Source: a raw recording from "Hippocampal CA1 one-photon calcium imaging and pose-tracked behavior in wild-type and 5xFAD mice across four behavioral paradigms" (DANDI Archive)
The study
The collection covers open-field exploration and contextual fear learning, and was made for asking how CA1 cells represent place, movement, objects and context across days, genotypes and treatments. This is one recording of many, not chosen for what it shows.

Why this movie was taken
A freely moving wild-type male, 8 months old, explores a round 98 cm arena with black, white and striped floor sectors, a week after a session on a striped floor. No drug is listed. Dorsal CA1 is filmed through a GRIN lens with a head-mounted miniscope; GCaMP6s brightens as calcium rises in active neurons. Left: fluorescence, fixed contrast. Right: local dF/F above each pixel's 30th percentile, diffuse background removed, black 0 to white +43.3%; field-wide changes show only on the left. The clip lasts 59.52 s, from 371 s into the session: 169 frames, each averaging 7 raw frames (about 0.35 s), so fast changes are blurred. Pixels 2.53 µm; rigid motion correction; lossy compression. The animal is not shown. Scored behaviour: rearing 0.1-2.3, 2.7-4.7, 19.0-19.5, 28.1-28.7 and 36.6-37.3 s; slow (1-3 cm/s) 10-16 and 48-50 s; fastest 30-32 and 34-36 s; mostly by the wall until 21.7 s, then repeated centre visits.

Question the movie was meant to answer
Which CA1 cells change in brightness, when and where in the field, and does this relate to the mouse's movement, rearing or position?

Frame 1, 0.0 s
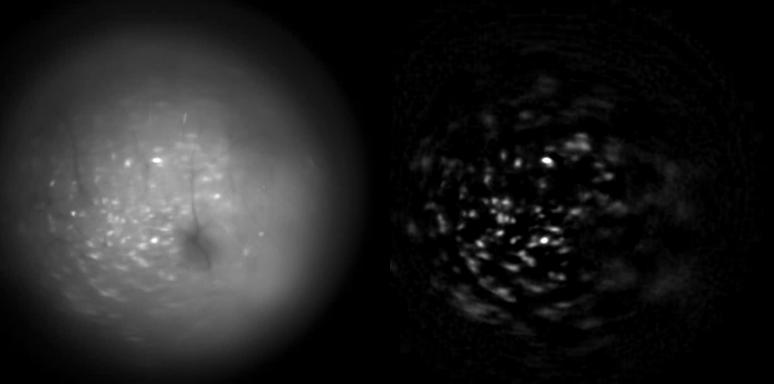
The field is dorsal CA1, where pyramidal cells pack into a thin layer and send dendrites into the neuropil beneath the lens. When a cell fires, especially in bursts, calcium enters through voltage-gated channels and GCaMP6s brightens; its decay over a second or more makes each glow a record of recent spiking. In other work, many CA1 cells fire in place fields during running, while pauses favour sharp-wave ripples that recruit cells together. Here the test is whether particular cells follow the wild-type mouse's movement, rearing or position.

The network is already active: dozens of soma-sized spots stand above their own baselines, densest on the side of the field left of the dark vessel and its shadowed patch. Two cells are strongest, one high in the field and one just beside that patch, so they have probably just burst. The opposite side shows only faint, diffuse signal, perhaps because cells there are out of focus or poorly labelled rather than silent. Blood absorbs light, so vessels appear as dark lines.

The mouse is by the wall, about to rear. Widespread activity could be a shared population event, overlapping tails of separate transients, or partly a focus shift; one frame cannot decide.

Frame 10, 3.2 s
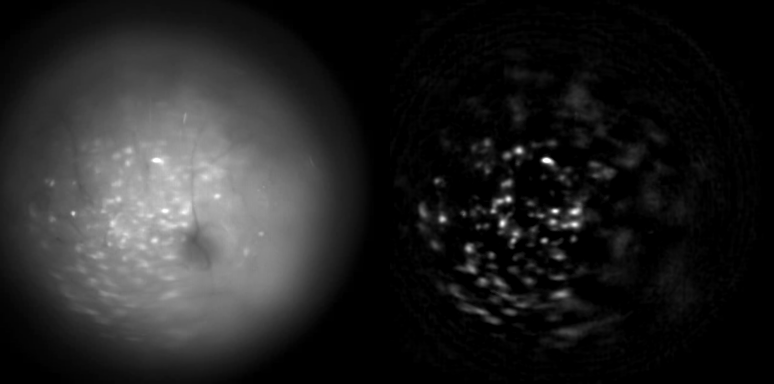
CA1 activity passes between partly different sets of cells across the two rears, which favours overlapping separate transients over a single population event. The strong cell beside the shadowed patch fades over about 3 s, as expected when GCaMP6s loses calcium after a burst. The strong cell high in the field stays near the display ceiling throughout, so it probably keeps firing or bursts again.

Early in the first rear, by 0.7 s, cells beside that persistent one brighten along with elongated patches at the lower-left edge. Those patches then weaken, while one of the upper cells remains bright. From 2.8 s, as the second rear begins, a compact group between the vessel and its neighbouring cells switches on and strengthens by 3.2 s.

This group was weak during the first rear, so rearing alone does not explain it. Shared input could recruit neighbours together, but tissue tilt as the head lifts could also bring them into focus; the nearby fading cell argues against a uniform focus shift.

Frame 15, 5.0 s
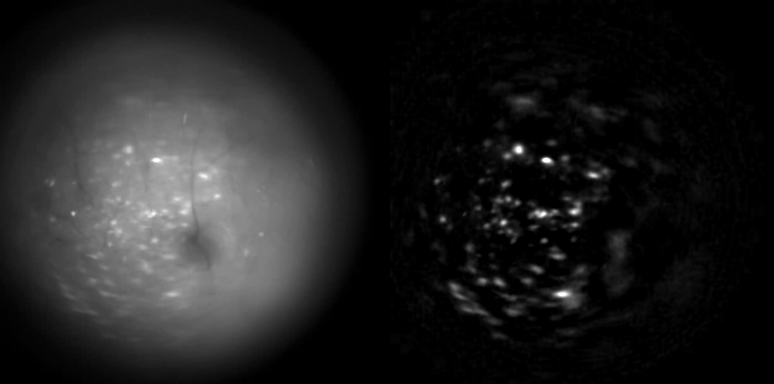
CA1 activity surges early in the second rear, then narrows to fewer cells as the shared background falls. By 3.5 s the field-wide glow has risen about 8% from its level at the rear's start and the area of bright cells has grown by nearly half, so recruitment here outlasts the rear's onset by about a second. The glow then drops about 11% by 5.0 s and many cells on the far left and in the middle fade, which probably reflects less summed neuropil and out-of-focus activity plus GCaMP6s decay, although blood volume or focus could contribute.

Some cells switch on in the surge and outlast it. One below the shadowed patch jumps between 2.8 and 3.5 s and stays bright; the cell beside the persistent upper one also strengthens by 3.5-3.9 s and holds. Within the compact group near the vessel, some cells weaken as neighbours on its left brighten from about 4.3 s, and a cell across the vessel rises toward 5.0 s. Such opposite changes among close neighbours favour separate firing over tilt alone.

A broad patch beyond the shadow also rises by 3.9 s, probably blurred deeper cells or neuropil. Rearing ends at 4.7 s without an abrupt switch, so these signals, blurred by slow decay, do not mark the rear's end.

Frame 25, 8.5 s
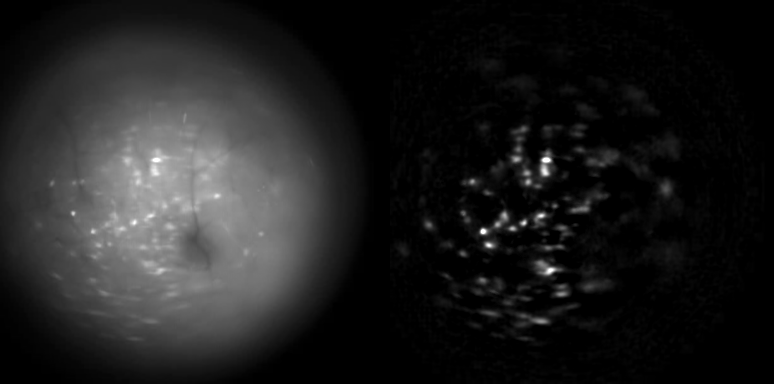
CA1 activity switches to a largely different set of cells after the rears, in two phases. Through 6.0 s the earlier set mostly decays: the cell beside the persistent upper one, the compact group near the vessel and the cell below the shadowed patch all weaken, as expected if they stop firing and GCaMP6s unloads calcium. Between 6.0 and 7.4 s new cells rise quickly: first a pair on the left and a patch low in the middle, then a slanting row of cells, a column high in the field and a cell just below the persistent one, which itself stays bright. Most hold to 8.5 s, while an elongated patch by the vessel fades.

The mouse is by the wall, neither rearing nor scored as slow, so a place-related change of ensemble is plausible, though position is not shown. The vessels stay put, which argues against sideways slippage, but the diffuse patches appearing across the vessel and a slightly brighter background leave a focus change possible.

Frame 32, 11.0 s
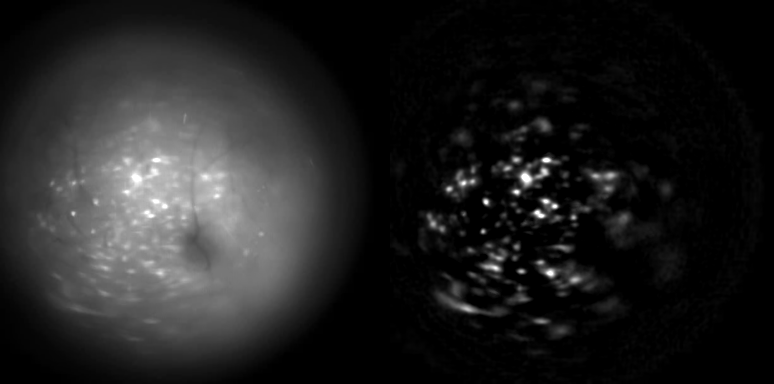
CA1 activity hands over to another set of cells as the mouse slows near the wall at about 10 s, and this time recruitment broadens. Until 9.2 s the earlier ensemble mostly persists, with the left pair and cells curving below it strengthening. The slanting row then largely fades, except for one cell near its upper end, and the column high in the field weakens more gradually, consistent with firing that stops while GCaMP6s releases calcium.

From 10.3 s new cells join in steps: the lower-left group and far-left cells first, then at 10.6 s neighbours above the shadowed patch and a cell beside the persistent one, which becomes the brightest by 11.0 s. Reduced running may favour synchronous recruitment, but this spread over about 0.7 s outlasts a typical single ripple; repeated ripples or changing place input remain possible.

The lower-left elongated patches also brightened during the first rear, so they are not rear-specific. Their broad shape, and blurred signals across the vessel, leave some focus change possible.

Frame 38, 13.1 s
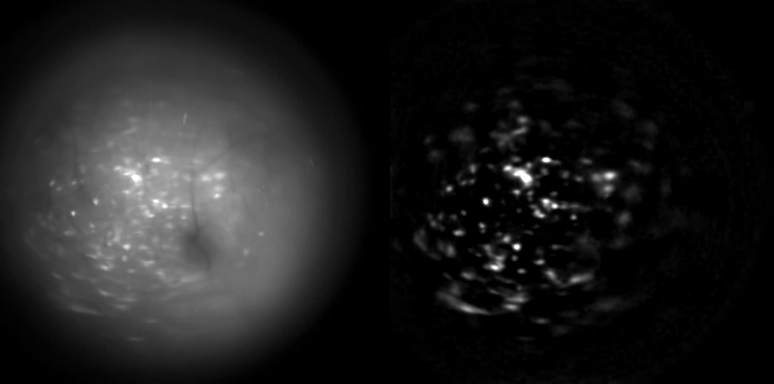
CA1 activity thins out after the broad recruitment, but it does so unevenly while the mouse remains slow by the wall. The far-left cells, the lower cell of the group beside the vessel and the bright cell below the shadowed patch fade over 1-2 s, as expected when firing drops and GCaMP6s releases calcium. The broad signal across the vessel also weakens, probably from deeper cells or neuropil.

Other cells switch on during this decline. A neighbouring pair in the lower middle rises by 11.3 s; one of them stays bright to 13.1 s while its partner weakens. From about 12.0 s, cells next to the brightest upper cell strengthen until their signals merge. The isolated cell on the left barely changes, so its firing probably continues.

These staggered onsets do not fit the decay of one synchronous event. At 1-3 cm/s the mouse covers only about 2-6 cm here, so changing place alone is a weak explanation; repeated ripples or head turning remain possible.

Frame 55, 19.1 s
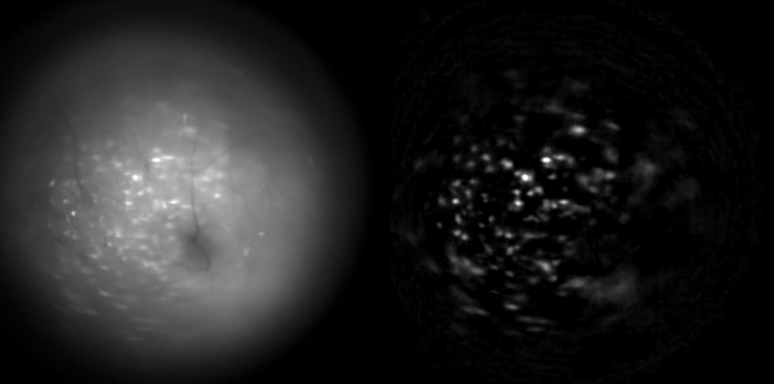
CA1 activity changes ensemble twice, around the end of the slow bout and again before the next rear. About 70% of the cells bright at 13.1 s are still bright at 14.2 s, though the total thins and the glow dips; then the isolated left cell and the bright lower-middle cell fade, so the left cell's apparently continuous firing does end. Between 15.2 and 16.3 s, a slanting row in the lower middle and a pair below the brightest upper cell switch on, while signal across the vessel strengthens and lengthens. The row largely fades by 18.1 s, as that upper cell's merged cluster shrinks and small cells farther left join beside the persistent cell's new neighbour.

Because the second handover precedes the rear at 19.0 s, rearing itself cannot have triggered it; faster movement, new location or preparation to rear are possible. By 19.1 s activity is spread over many weaker cells. The background is brighter, the upper main vessel sharpens while left-hand vessels lose contrast, and diffuse patches appear across the vessel, so tissue tilt probably contributes to this later pattern, though it poorly explains the earlier staggered, cell-by-cell changes.

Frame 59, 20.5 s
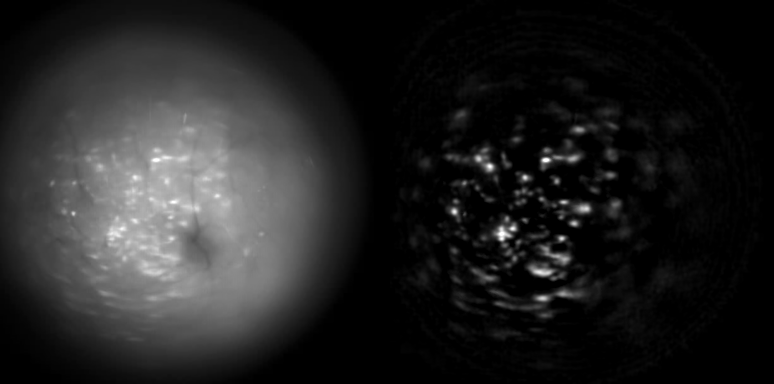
CA1 recruits a new, spatially clustered set of cells just after the rear, rather than at its start. During the rear, by 19.5 s, a row in the lower middle and the lower-left patches strengthen, while the broad signal across the vessel begins to fade. The sharper change comes at 20.2 s: a compact cluster at the left end of that row brightens within a frame, followed by 20.5 s by elongated patches near the shadowed area and a pair in the upper left. One of the two strong upper cells dims as the other stays bright, so this is not a uniform gain.

The near-synchronous onset probably reflects shared input, perhaps as the mouse drops and resumes moving, before centre visits begin. However, thin slivers beside a left-hand vessel and new curved streaks along the lower edge suggest slight tissue movement or refocusing, so some of the patches may be optical. The lower-left patches brighten with a rear again, but they also did so while the mouse was slow.

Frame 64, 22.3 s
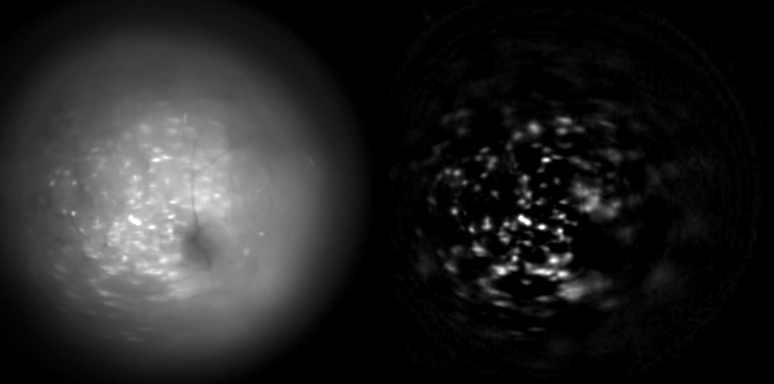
CA1 activity hands over again around the mouse's departure from the wall at 21.7 s, and the change begins before it. The compact cluster that switched on after the rear weakens substantially by 21.3 s and the upper-left pair fades more gradually. The elongated patches near the shadowed area largely persist, so the cells recruited together do not share one decay. The cluster's quick loss suits a brief burst, but is fast enough for GCaMP6s that slight refocusing may contribute.

A cell in the middle of the field appears at 21.3 s and strengthens to the brightest by 22.0 s, when a neighbour joins it. Its sustained rise suggests continued spiking, perhaps as the mouse enters a place field on the way inward, though one crossing cannot show that.

From 22.0 s a broad cloud spreads across the vessel and another below the shadow, while the background brightens. These probably reflect deeper cells or neuropil, with a focus change possible. The persistent upper cell stays bright throughout.

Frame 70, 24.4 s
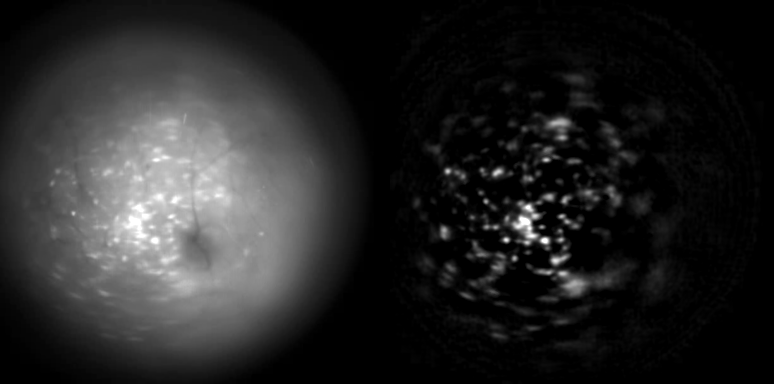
CA1 activity stays near its highest level so far during the first centre visit, while concentrating around the mid-field cell that rose as the mouse left the wall. That cell stays bright, and its neighbours join in steps: adjoining cells by 23.4 s, one above by 24.1 s, then more below, until their signals merge by 24.4 s. A separate cell just below switches on at 24.1 s, and a row in the upper left strengthens from 23.4 s. The isolated left cell that was bright while the mouse was slow also lights again at 23.4 s, now with the mouse moving at about 17 cm/s, so it does not need immobility. The growth over more than a second suggests successive recruitment under sustained drive rather than one brief synchronous burst. The mouse crosses the striped sector from 22.6 to 24.6 s, so changing location could supply it, but one passage cannot establish place coding.

The losses are local: the cloud across the vessel fades after 23.0 s, as do the elongated patches left of the shadowed area, and the long-persistent upper cell also weakens, so its prolonged activity is not constant. The main vessel sharpens as the cloud fades, so refocusing may contribute there, though it poorly explains the stepwise onsets within one cluster.

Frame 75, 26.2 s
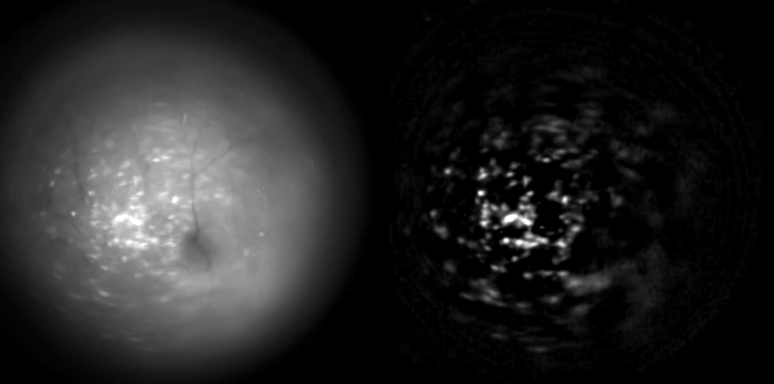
CA1 recruitment reaches its highest level so far at 25.5 s, about 0.6 s after the mouse leaves the centre for the wall, as the mid-field cluster spreads to its neighbours with no rear under way. The cluster changes little until 24.8 s. A column of cells to its left then begins to rise at 25.2 s, and by 25.5 s that column, cells at the cluster's left edge and a horizontal band just below are all bright, while the field-wide glow peaks too. The original brightest cell remains near the display ceiling and becomes the right part of an arc extending left; it begins to dim only by 26.2 s, when its left neighbour is the stronger. The separate bright cell below weakens sooner. The arc and band persist to 26.2 s, when another cell lights above the column.

Such clustered, nearly simultaneous onsets probably reflect shared input, from the return to the wall, a new heading or a brief population burst; one crossing cannot separate these. Meanwhile the broad upper patch breaks into weak streaks, the cloud below the shadow fades and left-hand vessels sharpen. Refocusing or slight tissue distortion may therefore contribute more here than to the preceding stepwise growth, and may even reshape the arc.

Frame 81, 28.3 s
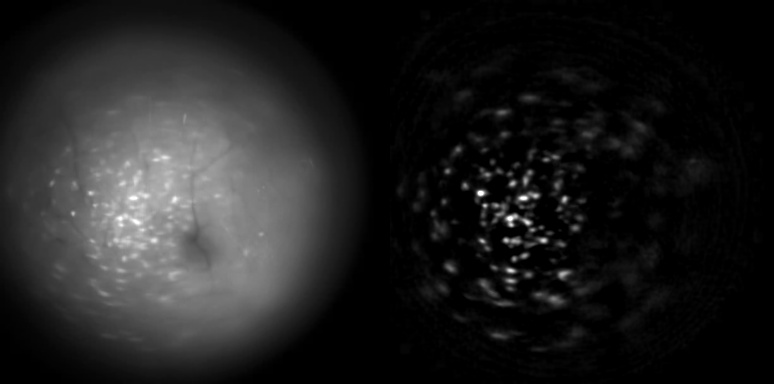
CA1 holds its clustered ensemble for over a second, then replaces part of it as the mouse begins to rear at 28.1 s. The arc and the band below it stay bright to about 27.6 s, longer than one brief burst would readily explain, so firing probably continued. The cell above the left-hand column strengthens by 26.6 s and stays bright, while a far-left group rises at 26.9 s and fades by 28.0 s. The arc and band then weaken and break into separate spots.

At 28.3 s a pair of cells just above the arc switches on, and a short column of lower-middle cells, faint at 28.0 s, becomes clear. Their timing fits rearing or the input leading into it, but the lower-left patches that brightened with earlier rears show no comparable surge.

The cloud below the shadow also fades, the background dims and left-hand vessels sharpen. Less neuropil activity could contribute, but head tilt refocusing the tissue may also have separated the merged signals and revealed some small cells.

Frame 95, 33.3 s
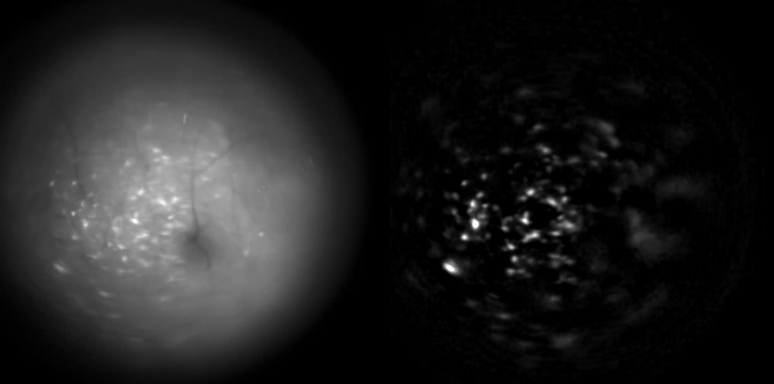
CA1 activity rebounds briefly after the rear, without returning to its level before it, then thins and changes membership through the fast movement at 30-32 s, so running does not simply raise activity everywhere. At 29.1 s the cell pair above the former arc merges and brightens, as does the lower-middle column, and the small field-wide peak follows at 29.8 s. That delay fits GCaMP6s integrating spikes from the rear or its end, but the mouse also enters the centre at 28.9 s, so landing and new location cannot be separated. The pair and arc fade first, while the lowest cells of the column stay bright to about 31.5 s and the original mid-field cell brightens again by 31.9 s.

A lower-left cell, faint at 28.3 s, climbs steeply from 28.7 s, reaches the display ceiling by 29.4 s and stays there to 33.3 s. That outlasts one brief burst, so repeated firing is likely. It spans fast and slower movement, striped and black sectors, a return to the wall and a second entry to the centre, so neither speed nor a single small place explains it well.

After the run, a left-hand group strengthens, with one cell strongest at 33.3 s. The cloud beyond the shadow also returns from 32.6 s, while left-hand vessels blur, so refocusing may contribute there.

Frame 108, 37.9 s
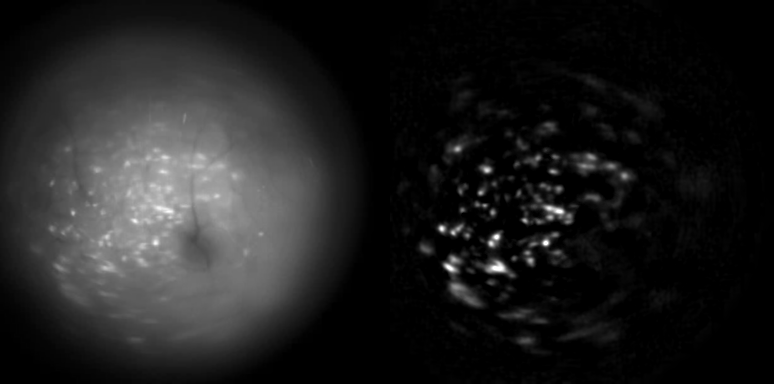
CA1 activity thins during the second fast bout, then changes membership around the rear and broadens just after it. An upper mid-field cell flares at 34.0 s and fades by 35.4 s along with much of the left-hand group, so fast movement again fails to raise activity generally. The lower-left cell stays bright throughout, outlasting two fast bouts and a rear, which weakens a single-place explanation and favours sustained or repeated firing.

By 36.1-36.5 s, before rear onset, an upper-left cell, a lower-middle cluster and a column near the vessel are active, and many hold to 37.2 s. The larger change begins at 37.6 s, and by 37.9 s a row beside the vessel, lower-left cells and signal across the vessel brighten together. The mouse lands and enters the centre at the same moment, 37.3 s, so shared input on landing and a change of place fit equally well. Earlier rears do not settle it: recruitment rose within about a second of the rears ending at 2.3 and 19.5 s, but fell after the one ending at 4.7 s and only rebounded after 28.7 s. The participants also differ each time, and lower-edge streaks with sharper left-hand vessels suggest refocusing contributes.

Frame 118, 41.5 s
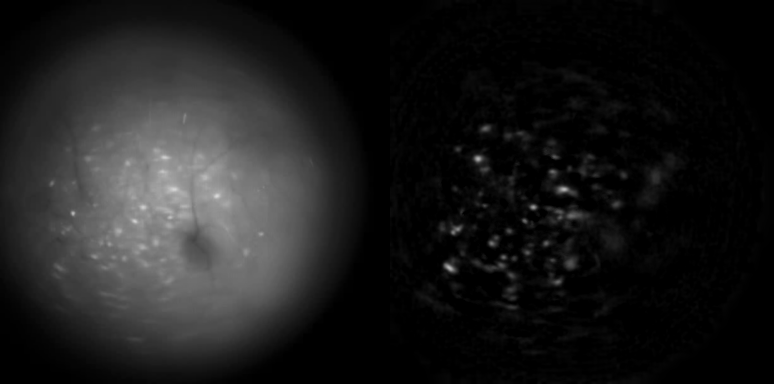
CA1 activity holds its post-rear peak for about a second, then falls across most of the ensemble as the mouse goes back to the wall, a more collective decline than the earlier handovers. By 38.6 s more cells have joined: one across the vessel, one just above the row beside it, and neighbours that merge into a lower-left band. These later additions mean that one synchronous burst at landing does not account for everything.

From 39.7 s the row, the band and the signal across the vessel fade together, and by 40.7 s most are weak. The mouse leaves the centre at 39.3 s and speeds up from about 13 to 19 cm/s, so the loss starts just after the change of zone and runs against any simple rise of activity with speed. A decline over 1-2 s fits the end of shared drive, perhaps location-related, while GCaMP6s releases calcium.

A few cells depart from the trend: the cell above the row is still bright at 41.5 s, and an upper-left cell strengthens from 40.7 s, probably through fresh firing. The background also dims by about 7%, so reduced neuropil signal may deepen the decline, especially in the broad lower-left patch; vessel sharpness barely changes, which gives refocusing little support here.

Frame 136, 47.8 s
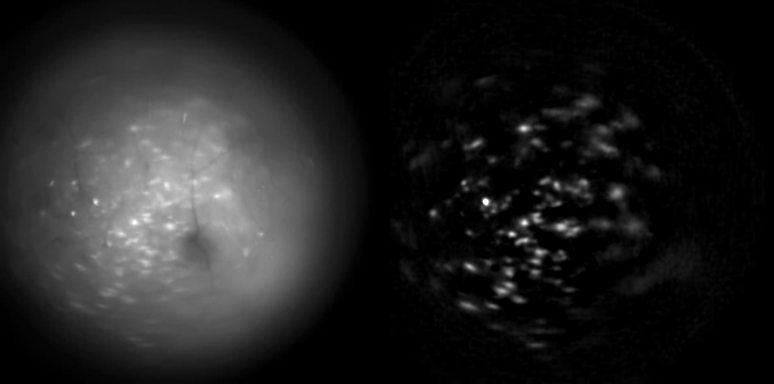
CA1 goes through a lull of almost 5 s while the mouse runs near the wall at about 16-23 cm/s, then recruits widely just before the mouse is scored as slow at 48 s. Until 46.1 s the ensemble stays sparse and still turns over: the upper-left cell and the cell above the former row fade, an upper mid-field cell rises at 43.6 s and weakens by 45.7 s, and the bright lower-left signal fades gradually. Firing has thinned rather than stopped. Such quiet during sustained running shows that speed alone does not set how many of these cells are active.

By 46.8 s small left-hand cells, a lower-middle group and clouds across the vessel have brightened. By 47.8 s one left cell becomes the brightest and the lower-middle cells strengthen, while the clouds break into patches. This growth over at least a second suggests sustained or repeated input, perhaps as the mouse decelerates or reaches a new place; it resembles the recruitment around the first slow bout, though here it precedes the scored slowing. With no rear under way, landing is not required for broad recruitment.

The central background brightens too, which fits more neuropil activity, but blurred left-hand vessels at 47.8 s and the shifting clouds point to some refocusing.

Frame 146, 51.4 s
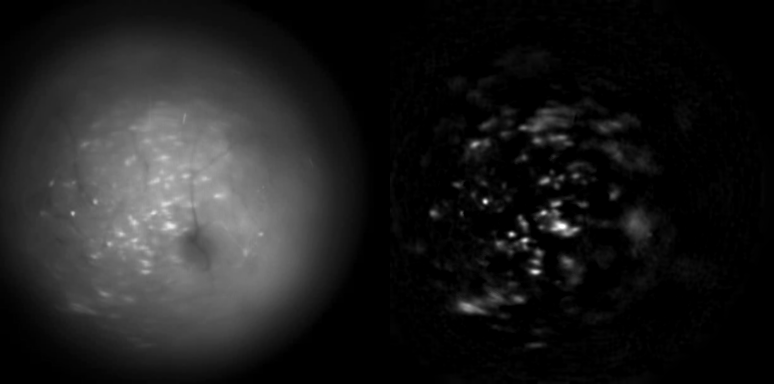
CA1 activity concentrates in a cluster beside the shadowed patch as the mouse slows, and this cluster outlasts the scored slow bout. Its cells strengthen by 48.5 s, merge into the strongest signal by 49.6 s and remain bright at 51.4 s, after slowing ends at 50 s. About 3 s of elevated calcium suggests repeated firing or bursts. Reduced speed could favour ripple-related recruitment, but the persistence also fits steady place or heading input, and a single ripple is too brief.

The rest of the ensemble does not follow together. The formerly brightest left cell weakens gradually, consistent with less firing and GCaMP6s decay, and many small lower-left cells fade by 49.6 s. A lower-middle column outlasts them, its lowest cell becoming prominent by 50.3 s.

By 51.4 s the background dims and several cells weaken, yet a cloud across the vessel and a lower-left band grow. Those broad signals, with the upper cell blurring into streaks and left-hand vessels sharpening, probably include refocusing.

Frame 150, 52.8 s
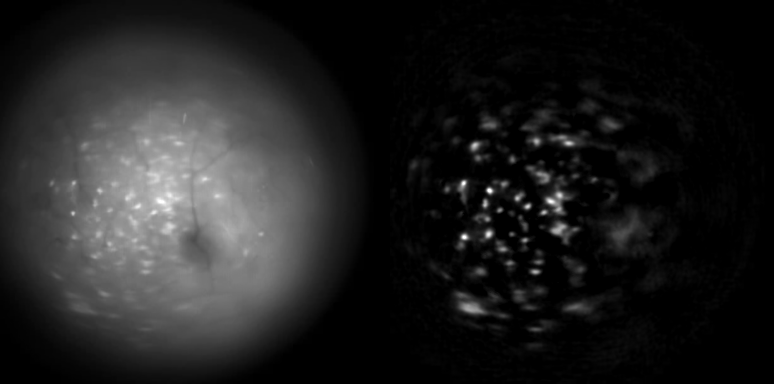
CA1 recruits broadly again as the mouse enters the centre at 51.4 s and the white sector at 51.6 s, more than a second after the slow bout and with no rear under way. The upper-left pair strengthens first, by 52.1 s, along with cells just above the cluster beside the shadowed patch. Many small cells across the left side then appear by 52.4 s, and more brighten by 52.8 s. Onset within a second of the change of zone makes a new place or heading a reasonable cause, although this is the clip's only visit to that sector, so repetition cannot be tested. The spread over about a second fits shared input arriving repeatedly or moving through the population; a single ripple is again too brief.

The cluster that outlasted slowing now weakens as the cells above it become brighter, and the formerly brightest left cell fades while a close neighbour switches on. These opposite changes favour a real handover of firing. However, a sliver beside the left-hand vessel, lower-edge streaks and the spreading cloud across the main vessel suggest that tissue movement or refocusing also adds signal.

